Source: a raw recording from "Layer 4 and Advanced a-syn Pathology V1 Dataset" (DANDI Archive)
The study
Alpha-synuclein preformed fibrils, which seed Lewy-like aggregates, were injected into mouse primary visual cortex (V1). Neuronal calcium was then imaged in living mice, in layer 4 at 3-6 months and in another mouse line at an advanced stage.

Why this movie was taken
It is one of many runs collected to follow V1 activity; nobody chose it for what it shows. Scnn1a-Cre:GCaMP8s mouse 1461 was imaged by two-photon microscopy 4 months after injection; the file does not say whether it got fibrils or was a control. GCaMP8s, mainly in layer 4 excitatory neurons, brightens when they fire and does not label aggregates. The run is labelled DG, read as drifting gratings; stimulus times are not stored. Left: fluorescence, fixed contrast. Right: dF/F, the rise above each pixel's 30th percentile in this clip, black 0% to white +115%; speckle is noise, embossed edges are motion. The clip has 150 frames over 0-59.6 s, about 0.4 s apart, each averaging 4 raw frames taken at 10 per second, so brief events are blurred. Frames were rigidly aligned and smoothed. It excerpts 600 of 1500 raw frames. Scale not recorded; the picture may be rotated or mirrored.

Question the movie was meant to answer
Which labelled cells change in calcium signal during the visual stimulation run, when, and how are they distributed across the field?

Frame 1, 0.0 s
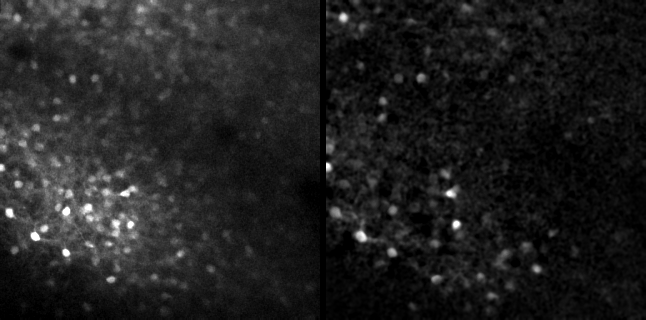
Layer 4 excitatory neurons of mouse V1 take visual input from the thalamus and from one another, then pass it on to other layers. When one fires, voltage-gated channels admit calcium, GCaMP8s binds it and brightens, and the signal falls as calcium is cleared, so dF/F stands in for recent spiking. Drifting gratings should recruit cells according to their preferred orientation, direction and receptive-field position. The wider study asks whether seeded alpha-synuclein alters such activity, but this mouse's treatment is unknown and the reporter cannot show aggregates.

As the clip opens, a sparse subset of neurons is already elevated. Most lie in or around a crowded patch of labelled somata and glowing neuropil, with a few in the sparser tissue beyond it. One active cell's signal extends into thin processes, probably proximal dendrites, and in a touching pair one soma is far brighter than its partner, so neighbours are not firing as a block. Many cells bright in raw fluorescence show little dF/F; steady brightness may reflect expression, resting calcium or sustained firing. The dim side has few visible cells, perhaps from weaker expression, depth or optical access, so its quiet cannot be read as silence. Whether a grating is on now is unknown.

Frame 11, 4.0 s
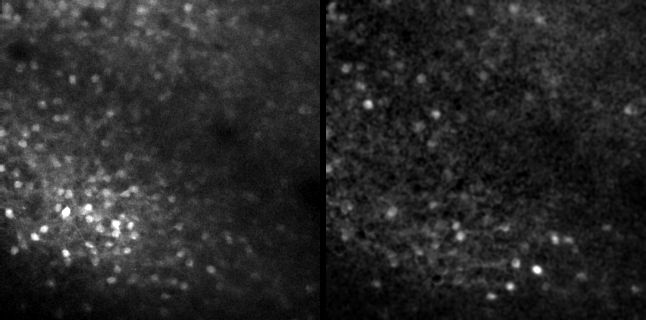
The active ensemble is turning over: most neurons that opened the clip elevated are falling silent while a different subset takes over. In the crowded patch, the cell with glowing processes fades mostly within the first second, whereas a strongly active soma holds until about 1.2 s and is near baseline by 2.8 s. GCaMP8s itself decays within a few hundred milliseconds, so that plateau probably reflects continued spiking that then stopped.

From about 2 s, cells beyond the patch rise and stay up, including a neighbouring pair in the sparser tissue, while one neuron there remains bright throughout. Two adjacent somata in the patch trade places, one waning as the other brightens, again arguing for cell-by-cell drive. A change of grating could select differently tuned cells this way, but so could spontaneous activity or a change in arousal. At 4.0 s raw fluorescence steps up by about 7% across the whole field, in the patch and the sparser tissue alike, probably from many axons and dendrites; slight movement can ring somata with edges but does not brighten whole regions.

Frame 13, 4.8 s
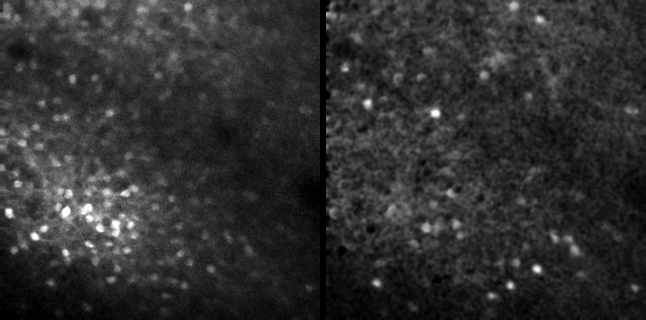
Recruitment continues cell by cell while a broad, weaker signal builds across the whole field. One soma well outside the crowded patch, modestly active at 4.0 s, brightens strongly only in the last step, whereas a cell beyond the patch's far margin is up by 4.4 s and stays up. A third soma joins the neighbouring pair in the sparser tissue, and a new cell appears within the patch. Meanwhile, the lower of the two adjacent somata there fades. The staggered starts argue against a single synchronous volley, though a persistently bright neuron spans the whole interval.

The diffuse rise looks densest around the patch, but in proportion it is at least as large elsewhere: raw fluorescence climbs about 6% in the patch and 9% in the sparser tissue and on the dim side. It is probably mostly neuropil, pooling many axons and dendrites under shared input. Crescent-edged somata at 4.4 s do show slight movement, yet the signal keeps climbing at 4.8 s after their outlines recover; only a shift in depth would remain as an alternative. Against it, a few somata look dark, including one bright in raw fluorescence, so they are at or below baseline: steady brightness there does not mean current firing.

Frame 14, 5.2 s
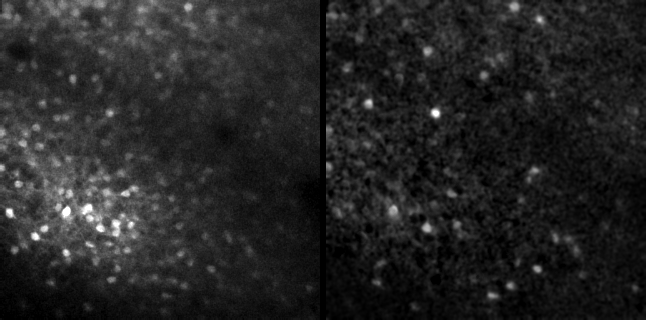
The broad signal collapses within one 0.4 s step, while several neurons stay active and a few new ones join. Raw fluorescence falls about 9% in the crowded patch, the sparser tissue and the dim side together, and the pattern of labelled somata hardly changes as it does so. A shared burst of input to the neuropil that has just ended is therefore the likelier explanation, since GCaMP8s clears quickly; sideways movement would not dim every region at once, though a small shift in depth cannot be excluded.

Individual cells do not follow that fall together. The brightest isolated soma holds its level and one patch soma stays up, whereas the three-cell group in the sparser tissue and a soma just outside the patch fade markedly. Meanwhile a raw-bright patch neuron fills in as a whole soma, a distant cell brightens, and a small pair beyond the patch becomes clearer. Such opposite changes argue for cell-specific spiking, though whether a grating changed remains unknown.

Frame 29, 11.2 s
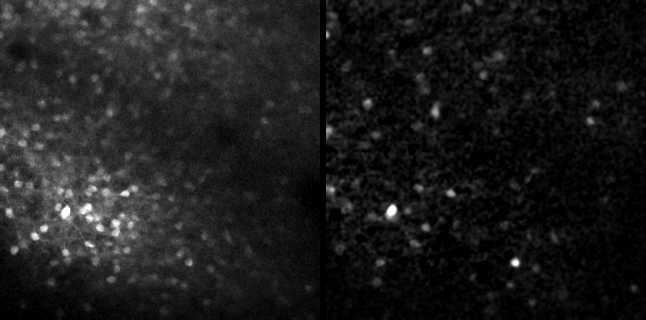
One patch neuron dominates a long bout of activity while much of the ensemble around it keeps changing. The raw-bright cell that was filling in at 5.2 s reaches the top of the dF/F range by 6.4 s, with a short process, probably a proximal dendrite, also lit. It is still very bright at 11.2 s, far longer than GCaMP8s takes to decay, so it is probably firing repeatedly. An isolated neuron above the patch is nearly as persistent.

Its neighbours follow different schedules. A nearby patch soma peaks around 7-9 s and then drops, a pair above the patch rises by 6.4 s and wanes gradually, and cells at the patch margin strengthen around 9-10 s. Well beyond the patch, one neuron climbs from faint at 8.0 s to strong by about 10 s as older active cells nearby fade. Two small somata on the dim side are active at 11.2 s, so that region does contain responsive neurons.

A second field-wide surge cuts across these schedules: raw fluorescence jumps about 10% in one step at 9.6 s in every region and subsides by 10.4 s, probably shared neuropil input. Overlapping gratings and tuning could produce this staggering, as could ongoing cortical activity.

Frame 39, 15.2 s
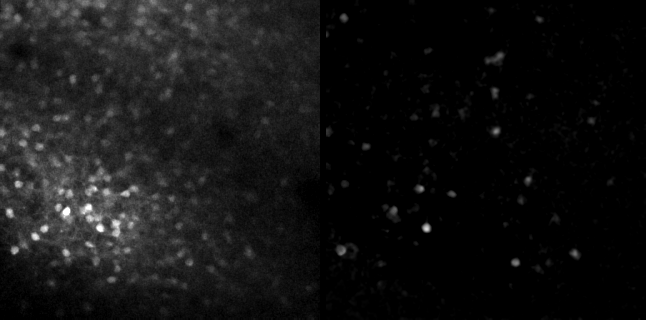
The long bout in the patch ends and a new ensemble takes over. The dominant neuron is still strong at 12.8 s, drops sharply at 13.2 s and lingers at a modest level until about 15 s, so its firing has probably slowed or stopped. A neuron at the patch's outer edge climbs from 11.2 s, peaks at 12.0 s and has lost more than half its signal by 13.2 s, a burst of about two seconds.

In the single step to 14.0 s several scattered neurons rise together: a patch soma, a cell well beyond the patch and members of a string of cells in the sparser tissue, while the pair above the patch fades. This onset is more coordinated than the earlier staggered ones. A new grating recruiting similarly tuned cells would fit, but so would a spontaneous network event.

Raw fluorescence rises about 13% across all regions between 12.8 and 14.0 s with these onsets. Streaked tissue at 13.2 s shows movement, which distorts single cells but would not brighten the whole field, so shared neuropil input probably contributes. The field signal then falls about 17% by 15.2 s with little change in the pattern of somata, and most of the new cells weaken while remaining visible, suggesting the shared input subsided.

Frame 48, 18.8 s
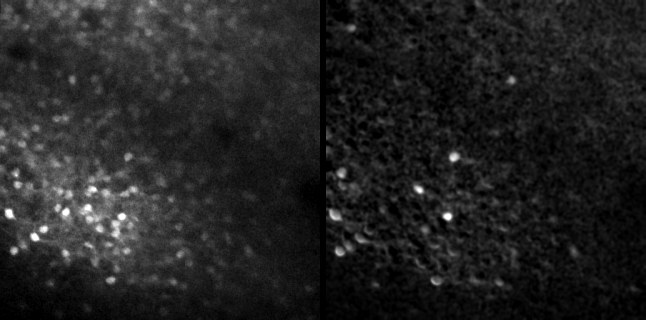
Within the crowded patch, activity passes to three neurons that start at different times and then fire together. One soma, already modestly active at 15.2 s, dims by 16.4 s, brightens sharply at 16.8 s and stays high, suggesting a second bout of spiking. A second is undetectable at 16.8 s but near the top of the dF/F range by 17.6-18.0 s, with a fine process, probably a dendrite, faintly visible. A third, at the patch margin, climbs gradually from 16.4 to about 18 s.

Meanwhile the brightest patch soma at 15.2 s holds until about 17.6 s and is faint by 18.8 s, while a brief adjacent pair comes and goes. The string of cells in the sparser tissue falls silent, but one neuron there becomes active from 16.4 s. Tuned responses to a changing grating or shifting local input could explain this overlap.

At 18.8 s raw fluorescence steps up 8-10% in the patch, the sparser tissue and the dim side together. The crescent-edged somata show that the tissue also moved, but a sideways shift would not brighten every region, so a shared neuropil input is probable as well.

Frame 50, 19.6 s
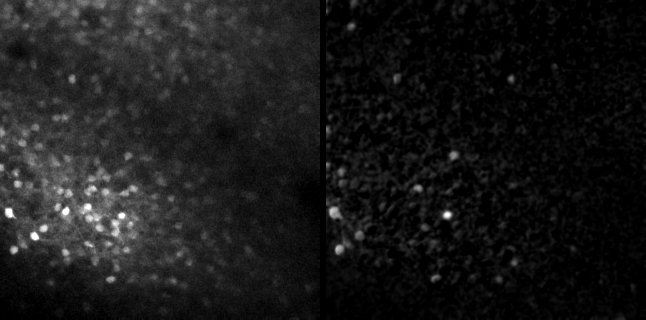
The three-neuron patch ensemble breaks up as the field-wide signal subsides. One soma stays near the top of the dF/F range through 19.6 s, while the other two, including the one at the upper patch margin, dim mainly after 19.2 s. Their spiking has probably slowed as their companion keeps firing, so co-activation did not bind them to a common ending.

Other active cells also diverge. Two strongly active somata at the patch's far edge remain elevated while a small neighbour of one disappears. An isolated neuron on the dim side weakens gradually, and a bright-labelled soma in the sparser tissue becomes modestly active at 19.6 s.

The haze falls in both steps, even where few somata are visible: raw fluorescence drops about 6% in the patch and 10-12% elsewhere by 19.6 s, probably as neuropil activity wanes. One crescent-edged soma regains a rounder outline meanwhile, so tissue movement also settles, making the smaller single-cell declines weak evidence for reduced spiking.

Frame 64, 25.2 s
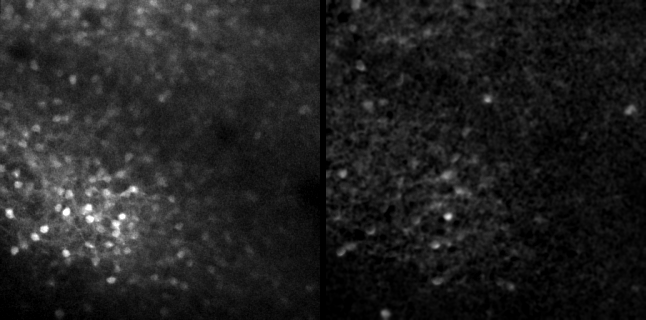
After a field-wide dip, layer 4 activity rebuilds around one persistently active patch neuron with largely different partners. By 20.4 s raw fluorescence has dropped about 11% across all regions, and it stays low until 21.2 s. This pushes most tissue below the baseline used for dF/F, so weaker somata vanish from view without necessarily falling silent; reduced neuropil activity is the likeliest cause. The persistent neuron dims but stays on, strengthens again by 22.4 s and remains bright at 25.2 s, probably through repeated firing. Of the two far-edge somata, one is gone by 21.6 s, while the other holds until about 23 s and then weakens.

Recruitment is staggered again. A neuron outside the patch appears by 22.4 s and stays on; one in the sparser tissue is faint then and strong by 24.4 s, when a cell on the dim side joins. Another far-edge patch soma is modest at 23.2 s, flares at 24.4 s and drops by 25.2 s, suggesting a short burst. Differing tuning or ongoing cortical activity could explain this.

From 24.0 to 25.2 s fluorescence climbs about 6% in the patch and 15% beyond it. This broad, soft haze fits returning neuropil activity, though a shift in depth cannot be excluded.

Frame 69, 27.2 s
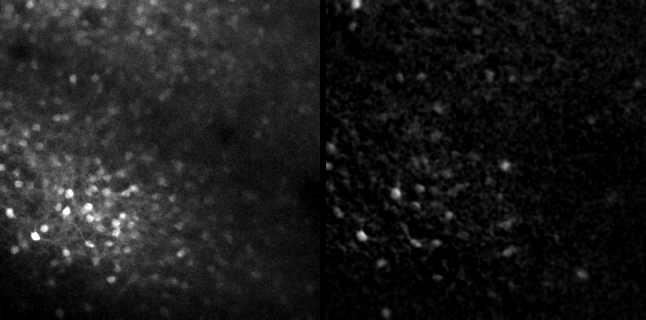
The patch hands over activity again: its long-active neuron winds down while new partners ignite. That neuron stays bright through 25.6 s, then drops to a modest signal by 26.4 s, so its repeated firing has probably slowed. Two somata near the upper margin peak at 25.6 s, one with a short process, probably a proximal dendrite, and then fade at different rates.

The replacements start in sequence. A far-edge soma, strongly active in the clip's first two seconds, brightens again from 26.0 s in raw fluorescence and is strong by 26.8 s. A second patch neuron is faint at 26.4 s and bright one step later, with a lit process, while a close neighbour rises more modestly. Outside the patch, the isolated neuron and the dim-side cell that were on at 25.2 s fall silent, and another neuron appears at 26.4 s and holds. A tuning-dependent switch or ongoing cortical activity would fit.

The haze lasts through 26.8 s and eases by about 5% across the field at 27.2 s while these somata stay active. Embossed texture from 26.0 s marks movement, but a loss this even suggests a modest fall in shared neuropil activity.

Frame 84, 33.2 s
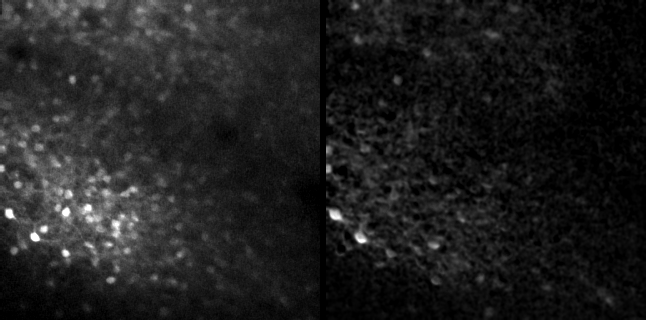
The patch ensemble winds down, and layer 4 activity rebuilds with different neurons before one earlier member returns. The two strongest patch somata of 27.2 s dim by 28.0 s, while a neuron outside the patch holds slightly longer. Raw fluorescence then falls about 16% across all regions from 27.6 to 28.8 s, and at 29.2 s dF/F is at or below baseline almost everywhere, with only crescent edges left. The steepest step, at 28.4 s, comes with almost no change in the pattern of somata, so reduced neuropil input is probable; the low background also hides weaker cells, so it is not clear network silence.

By 30.4 s a far-edge soma, also brighter in raw fluorescence, and a lower patch soma are strongly active, joined by a neuron in the sparser tissue, as field fluorescence recovers. All three weaken by 32.0 s as another patch-edge cell flares and then declines. At 33.2 s the first soma rebounds and the far-edge neuron active at 27.2 s lights again, suggesting separate bouts of firing. Repeated tuned input or recurrent activity could re-recruit them. The haze returning around the patch probably includes neuropil firing, although crescent edges persist.

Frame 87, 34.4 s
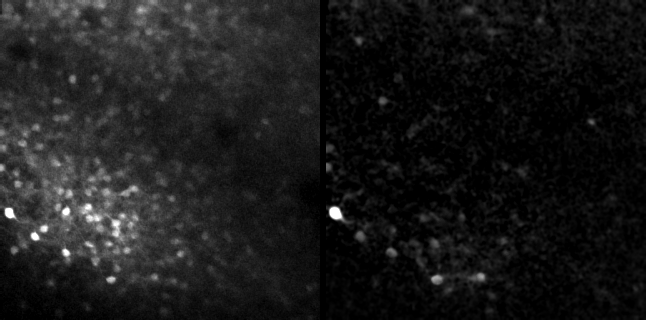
The two far-edge patch neurons that were co-active at 33.2 s now part ways. The outermost reaches the top of the dF/F range by 34.0 s and stays there, with a short process lit, probably a proximal dendrite filling with calcium as the cell keeps firing. Its companion declines stepwise to a modest signal, so its spiking has probably slowed.

New partners join along the patch's lower margin. One soma is only a faint outline until 33.6 s and bright by 34.0 s, while its neighbour builds more gradually; both remain active at 34.4 s. The thin signal between them may be a neurite, but it does not show that they are connected. Another patch soma rises more modestly, and a small cell on the dim side appears at 34.4 s.

Fine branching signal at 34.0 s may include active neurites, though embossing makes it uncertain. Haze then collapses in one step while these somata persist, so their firing outlasts any shared neuropil drive; refocusing could also contribute to that loss.

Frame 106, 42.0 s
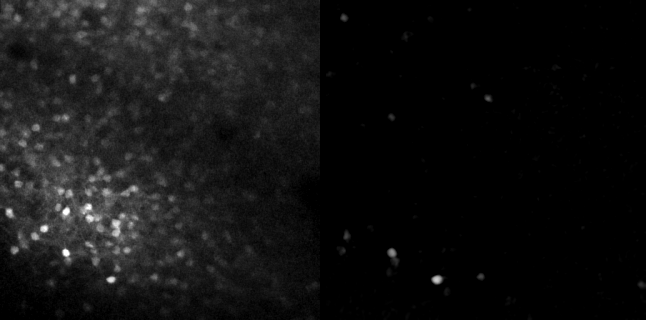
Firing shifts along the patch's lower margin: the two far-edge neurons drop out while two neighbours carry the activity. The companion that had faded by 34.4 s is near the top of the dF/F range at 35.6 s, so its decline was a pause. It and the outermost neuron are both lower by 36.8 s and essentially gone by 39.6 s. The patch neuron that dominated the long bout at 6-13 s fires again, flaring at 35.6 s with a lit process, probably a dendrite, and is faint by 36.8 s: the same cell can give a long bout or a brief one.

One lower-margin neuron stays bright from 35.6 s to 42.0 s, probably spiking repeatedly. A second peaks around 38.4-39.6 s, then wanes; the third fades after 39.6 s. Beyond the patch, one neuron is active at 36.8 s, undetectable by 40.8 s and on again at 42.0 s. Tuned or recurrent input could account for this turnover.

Field-wide fluorescence swings around these cells, rising about 19% from 37.2 to 38.0 s in every region. Streaking at 38.4 s marks movement, but so even a rise points to shared neuropil input. By 42.0 s the background is well below its usual level, leaving few neurons visible though not necessarily few active.

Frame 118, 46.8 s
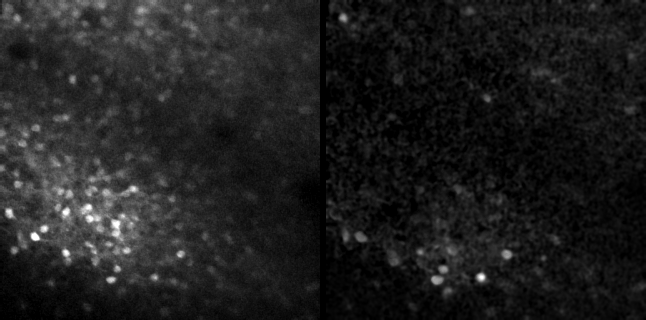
The patch's lower margin gains partners around a neuron that keeps signalling, while the surrounding neuropil surges and collapses twice. The long-active neuron dims by 42.8 s but stays elevated to 46.8 s, so it probably keeps spiking at a lower rate. A soma at the patch's outer edge peaks at 42.8 s and fades over the next 0.8 s, whereas another lower-margin neuron and its touching partner persist together until 44.4 s, then fade.

Replacements start one by one. The far-edge neuron active in earlier bouts is faint at 44.4 s, strong by 45.2-45.6 s, then weakens. A cell adjoining the long-active neuron lights by 45.2 s and stays on. A weakly active neighbour nears the top of the dF/F range by 46.8 s, as another margin soma brightens. In the sparser tissue, one neuron remains active throughout. Differing tuning or local recurrent drive could produce this.

Raw fluorescence rises about 24% across the field from 42.4 to 43.2 s, falls back by 44.4 s, then jumps 18% in one step at 45.2 s. Embossing at 45.2 s shows movement too, but the whole field brightening together fits shared neuropil input. A softer rise at 46.8 s, with rounder somata, fits it as well, though a depth shift remains possible.

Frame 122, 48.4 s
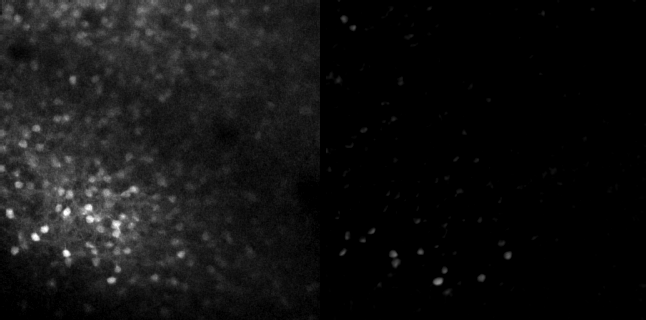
The broad signal collapses, but a small lower-margin ensemble stays active through it. The neuron nearest the top of the dF/F range at 46.8 s holds until 47.2 s and then steps down to a modest level, so its spiking has probably slowed. The long-active neuron declines less and is the strongest cell by 48.4 s, with its adjoining partner still weakly on.

Toward the far edge, two touching somata sharpen from a blur and the upper one brightens by 47.6 s. A nearby margin soma peaks then and fades, while the far-edge soma active at 46.8 s becomes faint. In the sparser tissue, a second neuron joins the persistent one from 47.2 s, whereas an isolated cell is nearly gone by 48.4 s.

From 47.2 to 48.4 s raw fluorescence falls about 20% in the patch, the sparser tissue and the dim side alike. Streaked texture at 47.6 s and crisper raw somata show movement and perhaps refocusing, so small brightness changes say little about single cells, but the last and largest step changes the pattern of somata hardly at all. A fall in shared neuropil input is therefore probable, and it also pulls weaker cells below the dF/F baseline.

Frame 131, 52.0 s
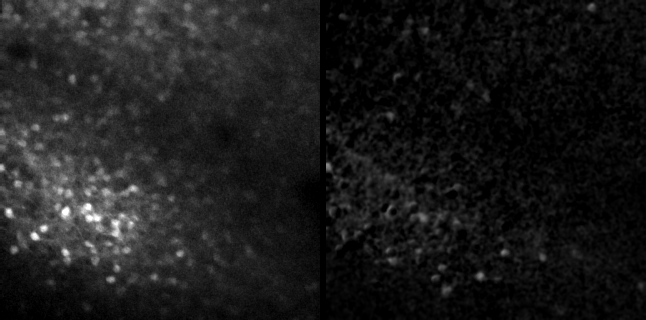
The lower-margin ensemble hands over its lead while other layer 4 neurons join briefly. The long-active neuron weakens in steps from 49.6 s and is faint by 52.0 s, so its prolonged firing has probably wound down. A margin neighbour, modest at 48.4 s, becomes the stronger cell by 50.4 s and stays on, joined by another soma that brightens until about 51.2 s.

Within the patch, one soma is clear at 49.6 s and lost in the background by 51.2 s, while another flares at 50.4 s and then fades, its spiky outline perhaps including proximal dendrites. Beyond the patch, a small cluster in the sparser tissue rises and falls over the same two seconds, and a neuron at the dim side's far corner lasts longer. Shared tuning or a local network event could explain this overlap.

By 52.0 s haze fills the patch around somata that look dark. Neuropil firing without those cells would fit, but the shifted, ringed outlines also implicate movement or defocus.

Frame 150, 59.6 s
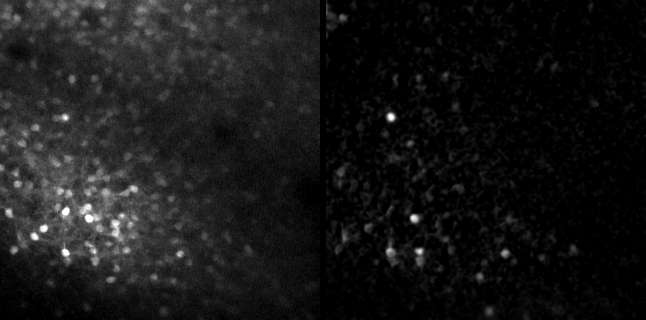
One patch neuron anchors the final ensemble while its partners change. At 53.2 s an isolated neuron beyond the patch and a far-edge patch soma are bright, but streaked texture makes weaker signals then unreliable. By 54.4 s the anchor is strong alongside two lower-margin neurons, which are weaker by 56.0 s as another far-edge soma, a repeat participant, flares. The anchor persists, reaches the top of the dF/F range at 58.4 s and remains on at 59.6 s, probably through repeated spiking. The far-edge soma fades, a touching pair in the lower patch brightens, and a neuron above the patch lights strongly only in the last second, in raw fluorescence too.

The far-edge soma's tail at 55.2-56.4 s follows a thin process also visible in raw fluorescence, so it is probably a dendrite filling with calcium; the anchor's apparent tail is probably a dimmer soma touching it. The haze has nearly vanished by 57.2 s while several somata stay active, so their signals do not depend on it, and fluorescence then rebounds about 12% field-wide at 58.0 s. The clip ends with fewer elevated neurons than it began with, the strongest of them in and just above the patch; without stimulus times, tuned drive and ongoing cortical activity remain inseparable.

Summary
Layer 4 excitatory neurons in V1 combine thalamic input with input from one another; spiking admits calcium, which GCaMP8s reports. Throughout the minute, a small, changing minority was clearly elevated. About 20 cells stood out in the first 10 s and usually 4-9 after 20 s; adaptation, arousal or slow drift could explain the decline. The strongest signals were mostly in one densely labelled patch, but weaker ones were widespread. Neurons usually joined and left individually, although several rose together at 14.0 s. Some bouts were brief, such as a patch-edge burst at 11.2-13.2 s. Others lasted seconds, probably through repeated spiking: one patch neuron dominated from about 6 to 13 s, another lasted from 17.6 s until about 25.6 s, and a lower-margin neuron stayed bright from 35.6 to 42.0 s, then remained elevated until about 49 s. Another patch neuron anchored the final ensemble from 54.4 to 59.6 s. Fluorescence across the whole field also rose and fell repeatedly, between about 82% and 121% of its median, with peaks including 4.8, 9.6, 14.0, 18.8, 38.0 and 43.2 s. Shared neuropil activity is the likeliest cause.

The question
The movie answers this partly. It shows clearly which cells change and when: isolated somata are strong at 0.0 s, one patch neuron dominates at 11.2 s, lower-margin neurons dominate at 42.0 s, and patch somata plus one above the patch are bright at 59.6 s. Strong activity clusters in the patch, but some cells lie in the sparser tissue and on the dim side (11.2 and 25.2 s). Uneven labelling, optical access and the damping of dim pixels in dF/F prevent reading that distribution as a map of responsiveness. Streaked frames (13.2, 38.4 s) make weak single-cell changes unreliable, and in dark frames (20.4, 28.8, 42.4 s) the field drops below the dF/F baseline, hiding weaker cells rather than proving silence. Without stimulus times or treatment, it cannot show grating tuning or an alpha-synuclein effect.

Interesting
1. The same neurons return in separate bouts with changing partners. One far-edge cell is active at about 0-2.4, 26.4-28.0, 33.2-38.8, 45.2-47.6 and 55-58 s, and the neuron dominating 6-13 s flares again at 35.6 s. Shared tuning or recurrent circuitry could cause this. I am confident of the recurrence, but not of the cause. Extracting traces from all 1500 raw frames and aligning them to stimulus times, with grey-screen and running or pupil controls, would test it.

2. Steady brightness and dF/F often disagree: some bright somata are dark at 4.8 s. Expression, resting calcium or sustained firing could differ between cells. The mismatch is clear, though the percentile baseline can hide constant firing. A calcium-independent co-label, or electrophysiology with calcium imaging, would separate these.

3. The whole field brightens and dims together while somata follow their own schedules. Sideways movement does not change regional brightness this much, and bright somata follow the swings less than the neuropil, which argues against fluctuating laser light; a depth shift cannot be fully excluded. Neuropil responses to gratings are spatially coherent in layer 2/3 of V1 (PMC5519560). The swings are about twice as large here (standard deviation 6.6%) as in a spontaneous run from this mouse (3.0%), and 5.7% in its other grating run. A rhythm near 4 s, the length of a published 2 s grey, 2 s grating cycle (PMC10060165), is clear in one other mouse's grating run and absent in the spontaneous run, but not reliable in this clip. Stimulus times and a static reference label would settle whether gratings drive it.

